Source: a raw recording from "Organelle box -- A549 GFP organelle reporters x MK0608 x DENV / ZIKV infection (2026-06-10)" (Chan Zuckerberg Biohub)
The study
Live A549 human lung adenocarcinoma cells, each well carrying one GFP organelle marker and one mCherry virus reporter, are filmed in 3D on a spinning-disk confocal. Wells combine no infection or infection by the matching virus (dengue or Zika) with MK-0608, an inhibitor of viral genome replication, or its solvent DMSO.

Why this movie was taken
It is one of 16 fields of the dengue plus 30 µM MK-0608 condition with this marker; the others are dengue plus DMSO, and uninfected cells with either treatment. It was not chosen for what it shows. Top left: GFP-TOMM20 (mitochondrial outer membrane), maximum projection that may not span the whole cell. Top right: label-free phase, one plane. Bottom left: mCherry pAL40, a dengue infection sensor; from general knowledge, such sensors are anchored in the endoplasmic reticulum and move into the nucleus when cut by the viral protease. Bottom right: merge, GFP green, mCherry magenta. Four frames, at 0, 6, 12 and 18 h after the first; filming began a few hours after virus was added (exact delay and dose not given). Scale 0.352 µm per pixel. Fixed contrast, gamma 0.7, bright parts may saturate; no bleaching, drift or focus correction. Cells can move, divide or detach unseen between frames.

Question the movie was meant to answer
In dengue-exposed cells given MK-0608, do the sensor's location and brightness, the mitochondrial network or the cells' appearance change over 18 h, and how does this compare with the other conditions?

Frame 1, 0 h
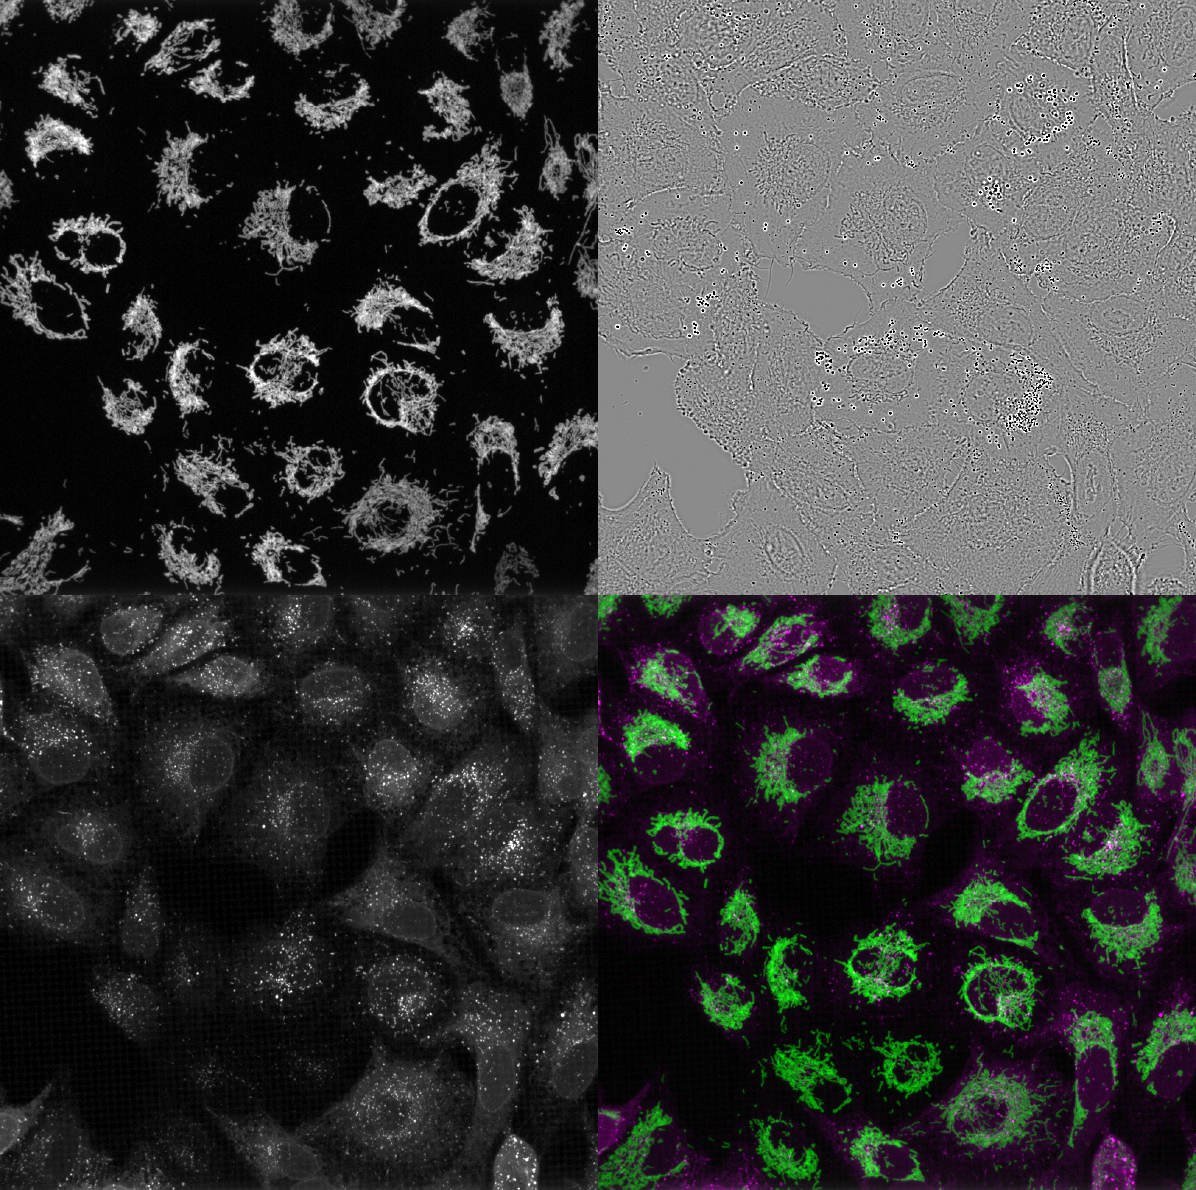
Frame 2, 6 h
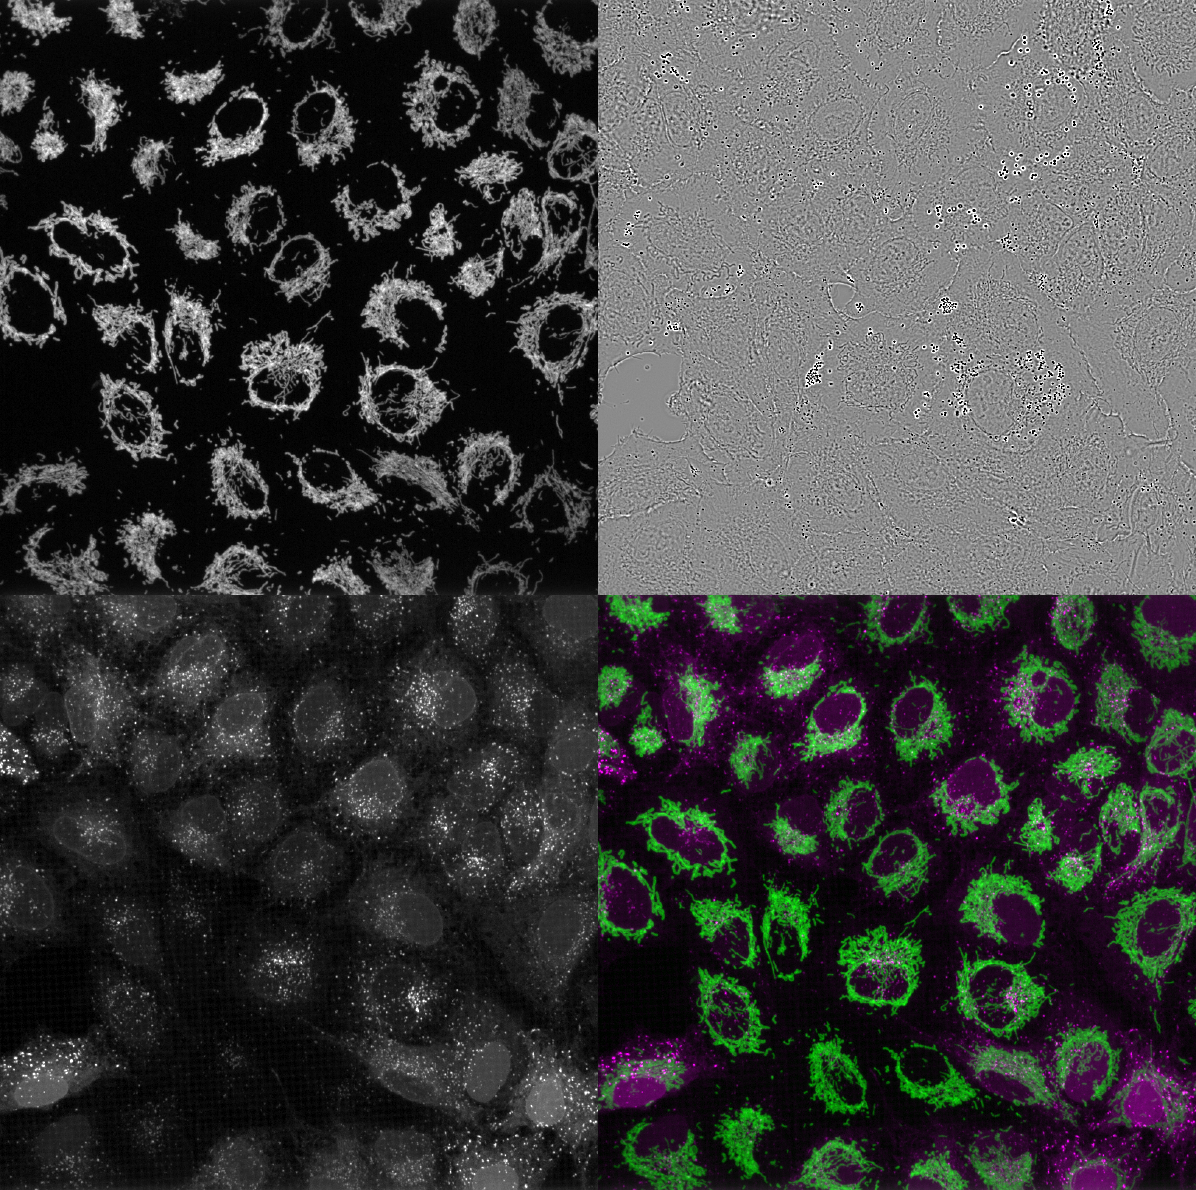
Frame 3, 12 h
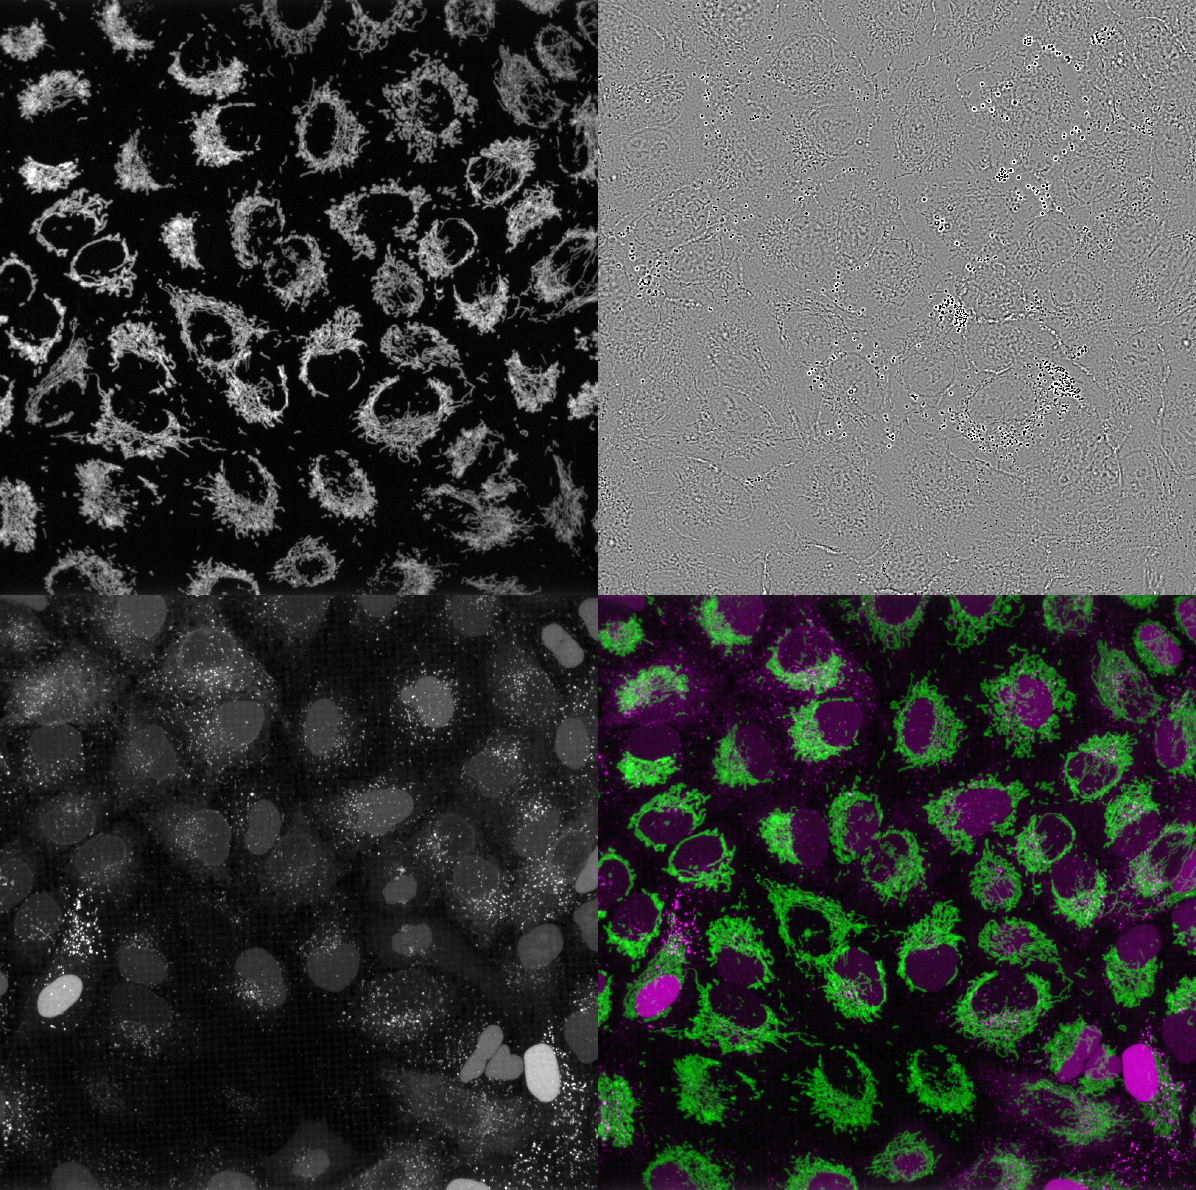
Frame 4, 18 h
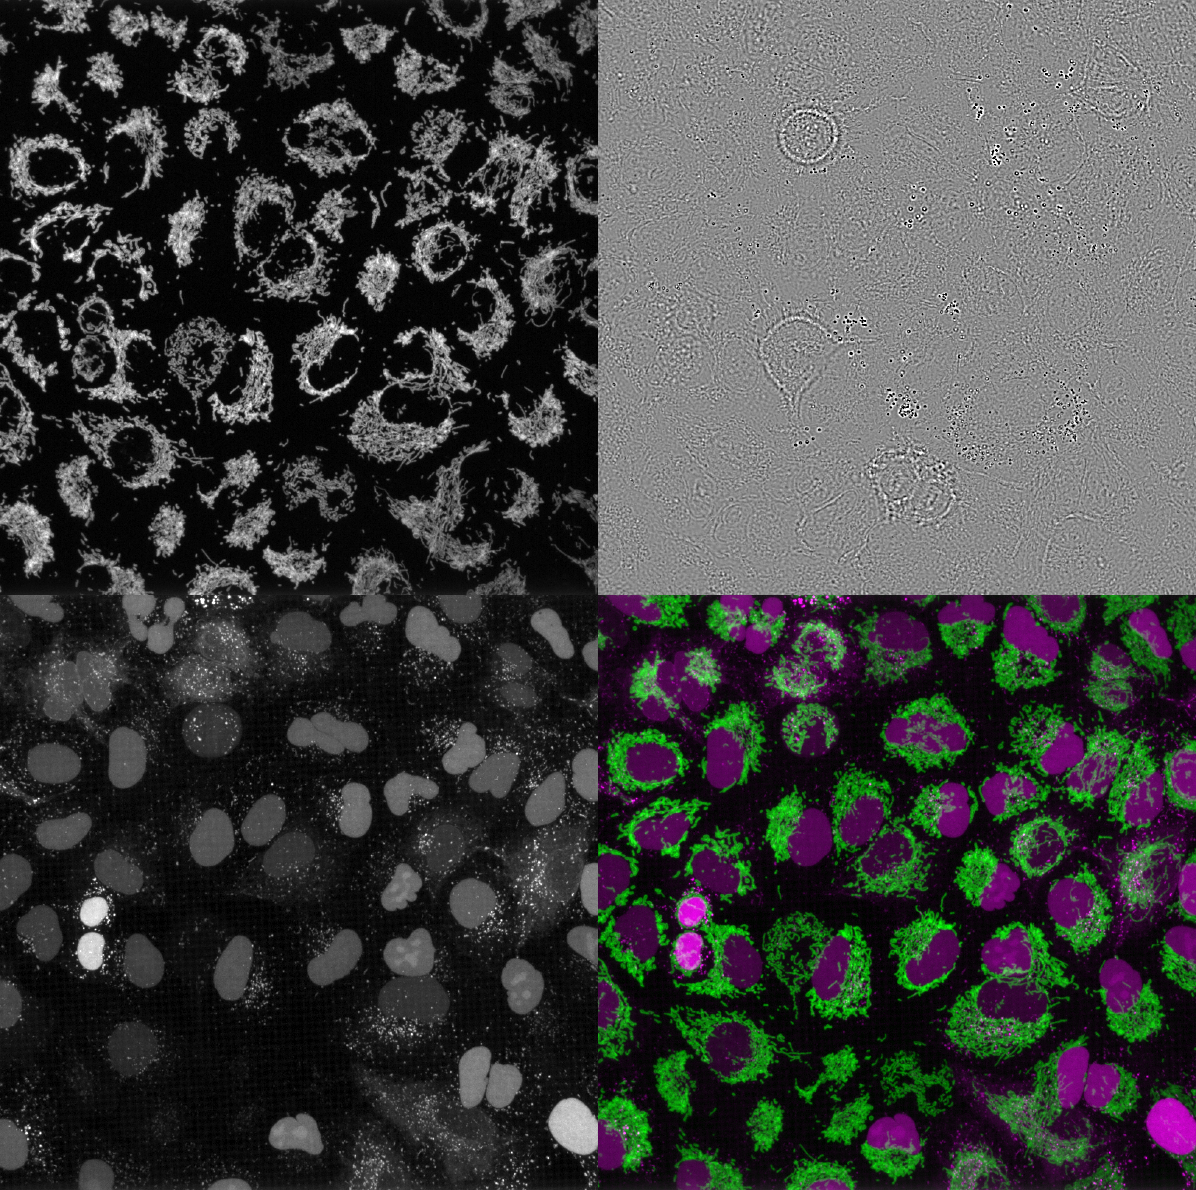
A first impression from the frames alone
Sensor cleavage runs almost to completion under a polymerase inhibitor, about one frame interval late. In the frames, the sensor is mostly cytoplasmic at 0 h, nuclear in a few cells at 6 h, in many at 12 h and in most at 18 h. By the comparison in the notes, infected DMSO fields do this about 6 h sooner and uninfected fields do not do it. If MK-0608 fully stopped amplification, only protease from incoming genomes should act. Inference: either residual replication is enough, or a sensitive, cumulative sensor is eventually cleared by very little protease. These two cases give different time courses: an accelerating curve for amplification, and a linear or saturating one for a fixed small protease pool. The steps from a few to many to most cells cannot separate them at 6 h spacing.

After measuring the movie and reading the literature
Dengue protease signal late, not absent, with antiviral
In one well of dengue-exposed cells given 30 µM of the polymerase inhibitor MK-0608, a viral protease sensor had still moved into the nucleus of 80% of scored cells (32 of 40, one field) by 18 h, roughly 6 to 9 h later than in one untreated infected well; whether the drug or a different virus dose caused the lag was not tested.

The cause could not be tested: each condition is one well, and virus dose, drug-addition time, viral RNA and NS3 are not in the record.

The observation itself holds. In dengue-exposed cells given MK-0608, the pAL40 sensor starts as a reticular and punctate cytoplasmic signal and ends in the nucleus of most cells. With TOMM20 marking cytoplasm, the median nuclear/cytoplasmic ratio was 0.96, 1.26, 2.53 and 10.4 at 0, 6, 12 and 18 h; cells above 3 went from 0 of 25 to 7%, 44% and 80% of 40. In a DMSO field 62% of 34 had passed 3 by 6 h. Uninfected cells with drug stayed near 1. About a fifth of scored cells remained below 3 at 18 h under drug, as in DMSO (77% above 3). My clicks were unblinded and favoured clear nuclei.

A measure needing no nuclear segmentation agrees. Cytoplasmic sensor fell by half at 13.7 and 14.2 h in two MK-0608 fields and at 5.7 and 5.6 h in two DMSO fields, and did not fall in either uninfected field. The lag is about 6 to 9 h, somewhat more than one frame interval. Flat uninfected curves speak against bleaching, projection or a direct drug effect.

The first reader thought 6 h spacing could not separate amplification from a fixed protease pool. The data lean further than that. The loss rate under drug rose in both fields from about 0.1 to 0.4 to 0.74 per 6 h, reaching the early DMSO rate of about 0.75. In yellow fever virus, reporter from incoming genomes without replication plateaus by 7 h, so a fixed pool should act at a constant or falling rate. This favours slowed but continuing amplification (inference, about 70%). It is not decisive: in one field the last two rate intervals overlap, and unsynchronised onset without amplification can also make a population rate rise. Incomplete inhibition is plausible because EC50s cited for this compound against flaviviruses, dengue included, are 5 to 15 µM, although it is reported active against dengue in A549 (dose curves not seen). A lower effective virus dose in the drug well could explain the lag alone.

No paper accompanies the data and searches found none. The nearest paper I opened, PMC9640912, films a similar ER-anchored sensor in untreated infection, with onset near 8 h and half-maximum near 14 h. What is left as new is a delayed sensor time course in one inhibitor-treated well: a modest case of a known kind. Replicate dose-matched wells with UV-inactivated or polymerase-dead virus would settle it.

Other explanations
1. Lower effective virus dose or other difference in well D2. About 15% as the whole cause of the lag; cannot be excluded with one well per arm. Mitochondria-covered area at 0 h, a rough density measure, is 0.21 and 0.25 in D2 and 0.23 and 0.18 in C2: overlapping, but C2_3 is sparsest, which could mean more virus per cell there. C2_1 is as dense as D2 and still early, which argues against density alone. This rival is compatible with replication continuing under drug.
2. Complete block, with a fixed small protease pool from incoming genomes and a cumulative sensor. About 10%. For: such translation is real and its product persists for 24 h. Against: almost no loss in the first 6 h of filming, then a rising rate. Survives with late or unsynchronised entry, slow accumulation or failing sensor resupply.
3. Drug added late or slowly activated. A reason for incomplete inhibition rather than a separate rival; not testable. In Zika, addition could be delayed to about 10 h with little loss of potency, at 178 µM.
4. Artefact (bleaching, focus, projection, display, drug-induced nuclear entry, confluence). Under 3%. A maximum projection lays cytoplasmic signal over nuclei and could distort any ratio, but it applies equally to uninfected fields, which stay flat, and filled nuclei with dark cytoplasm are visible directly.

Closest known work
Nearest opened: PMC9640912 (passages). ER-anchored dengue protease reporter, U2OS, MOI 10, filmed every 20 min; nuclear signal from about 8 h post infection, half-maximum about 14 h, mock flat; they describe a linear population increase. Same kind of sensor and readout; no polymerase inhibitor in the passages read. Left as new here: only the delayed time course in a MK-0608 well.
PMC5850402 (passages): A549, Zika protease reporter moving to the nucleus, live imaging, cleavage scales with virus dose; no inhibitor in passages read.
PMC12928577 (passages): MK-0608 active against DENV2 in A549 at MOI 2, fixed endpoint at 24 h; dose curves in an unseen supplement.
PMC4862633 (passages): MK-0608 (7DMA) on Zika; antigen block complete at a higher dose and not at 5.6 and 2.8 µM by the caption's wording; cites EC50 5-15 µM for flaviviruses including dengue; time of addition.
PMC7157815 (passages): incoming yellow fever genomes translated without replication, plateau by 7 h, insensitive to a replication inhibitor.
PMC11271582 (one passage): another dengue inhibitor, nothing comparable found.
PMC5697845 (not opened, abstract): dengue protease biosensor in BHK-21.

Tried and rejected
Automatic nuclear segmentation with sharp-edge and smoothness filters: the looser filter passed up to 9 objects per uninfected frame; the stricter gave 0-2 there but missed many plainly filled nuclei with adhering puncta (22 of 55 objects in D2_11 at 18 h, 30 of 58 in C2_1). Used only as a direction check. The contrast-only count has false positives at 0 h (up to 16/33), and its 0-to-6 h fall in D2_11 (12/41 to 6/46) is within that noise. First click measurement failed on a panel-size mismatch, rerun in a check. Clicks were unblinded and chosen as clear nuclei, which favours filled ones in infected fields. Single-cell tracking across 6 h gaps not attempted. Of three other MK-0608 fields only D2_7 was opened (limit of five movies).

